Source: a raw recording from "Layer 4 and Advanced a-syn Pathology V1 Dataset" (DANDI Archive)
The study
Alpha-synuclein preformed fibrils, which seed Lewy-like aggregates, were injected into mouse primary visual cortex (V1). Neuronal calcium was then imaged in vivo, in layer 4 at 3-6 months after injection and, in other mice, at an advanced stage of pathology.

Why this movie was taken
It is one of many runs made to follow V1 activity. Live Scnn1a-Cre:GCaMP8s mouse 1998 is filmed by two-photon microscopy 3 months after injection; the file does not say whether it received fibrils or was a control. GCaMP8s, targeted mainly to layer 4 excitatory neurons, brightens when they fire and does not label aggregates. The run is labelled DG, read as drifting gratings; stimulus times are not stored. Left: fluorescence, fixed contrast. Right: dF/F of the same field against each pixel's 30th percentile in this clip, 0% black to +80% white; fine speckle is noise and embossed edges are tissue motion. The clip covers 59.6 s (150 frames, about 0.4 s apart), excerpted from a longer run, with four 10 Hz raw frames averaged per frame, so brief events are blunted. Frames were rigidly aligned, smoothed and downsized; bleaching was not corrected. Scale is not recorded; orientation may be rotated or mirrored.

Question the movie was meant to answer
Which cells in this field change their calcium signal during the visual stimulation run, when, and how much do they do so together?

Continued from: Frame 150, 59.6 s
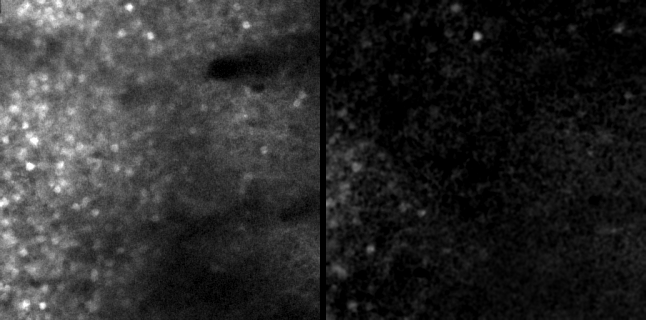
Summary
Layer 4 excitatory neurons receive visual thalamic input; spiking admits calcium, which GCaMP8s reports until it is cleared. V1 here ran through sparse, staggered bouts in which a few strongly active somata handed activity to others. One neuron plateaued early (1.6 to about 3.2 s). A sparse-side pair was raised at 1.2-3.6 s and again near 6.0 s, and another bout followed at 9.2-10.4 s. A mid-field neuron led from 12.8 s, and its neighbours stayed active to 18.8 s. A core fired from 21.2 s and again from 25.6 s, and partly overlapping cells rose at 28.8-30.4 s. New groups led at 34.0 and 40.8 s, and further sets followed at 46.0, 50.0-50.4, 53.2-54.4 and 58.4 s. By 59.6 s one upper-edge neuron, also active between 26 and 36 s, remained prominent.

Diffuse signal varied by about 30% and rose and fell roughly every 4 s, with a main period of 4.05 s and lows near 4, 8.4, 12.4, 24.4, 28, 32, 44, 48.4, 52.4 and 56.4 s; some cycles were irregular. The changes were much larger in labelled tissue than inside vessels, so leaked screen light is not the main cause. Lateral displacement showed no matching 4 s peak. Neuropil calcium is the best explanation, with focus changes adding to individual rises. Tissue displacement was clearest near 11.2-11.6 s and from 38.4 to about 42 s.

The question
Partly answered. Individual neurons clearly changed their calcium signal, mostly as bursts or plateaus lasting one to several seconds. The cleanest examples are the adjacent pair at 40.0-40.8 s, which rose while the background fell, and the upper-edge neuron at 58.0-59.6 s. The field as a whole shared a 4 s modulation that probably follows the grating schedule. A similar period appears in another run from this mouse and is suggested in one of two other mice checked. Strong somatic co-activity was limited to small, shifting groups, best seen from 21.2 to 26.4 s; partners usually started or stopped separately. Whether the somata themselves keep the 4 s beat is unsettled: their onsets seem to follow it after a simple background subtraction, but not under a stricter one. The many-cell rises at 18.0 and 47.2 s cannot be taken as somatic synchrony because the tissue moved. Without stimulus times, the movie cannot establish tuning. It also says nothing about fibril effects.

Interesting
1. The tissue-wide signal pulses about every 4 s while different somata lead each pulse. In layer 2/3, neuropil responses to gratings are more reliable than those of nearby cells, and neuropil fluctuations are coherent over at least 200 µm (PMC5519560), so each stimulus could drive common neuropil input but only the tuned cells. Confidence is moderate to high for the period and moderate for its stimulus origin. Test: align to stimulus times and repeat with the screen off and with a calcium-insensitive label.

2. The adjacent inner somata started at different times (40.0-40.8 s) but faded together by 44.0 s. Shared input reaching cells with different thresholds or tuning could do this. Confidence in the onset difference is moderate, and in its cause low. Test: measure both tuning curves at higher frame rate, then record membrane potentials by paired patch clamp.

3. In the core active from 21 s, the upper-edge cell kept about four fifths of its peak through the lull at 24-25 s, a dense-side partner about half, and the mid-field cell about a fifth before rising again. Cells may differ in sustained firing or in calcium clearance. Confidence that they differ is moderate, although the display ceiling hides detail. Test: unsaturated fast imaging with simultaneous cell-attached recording.

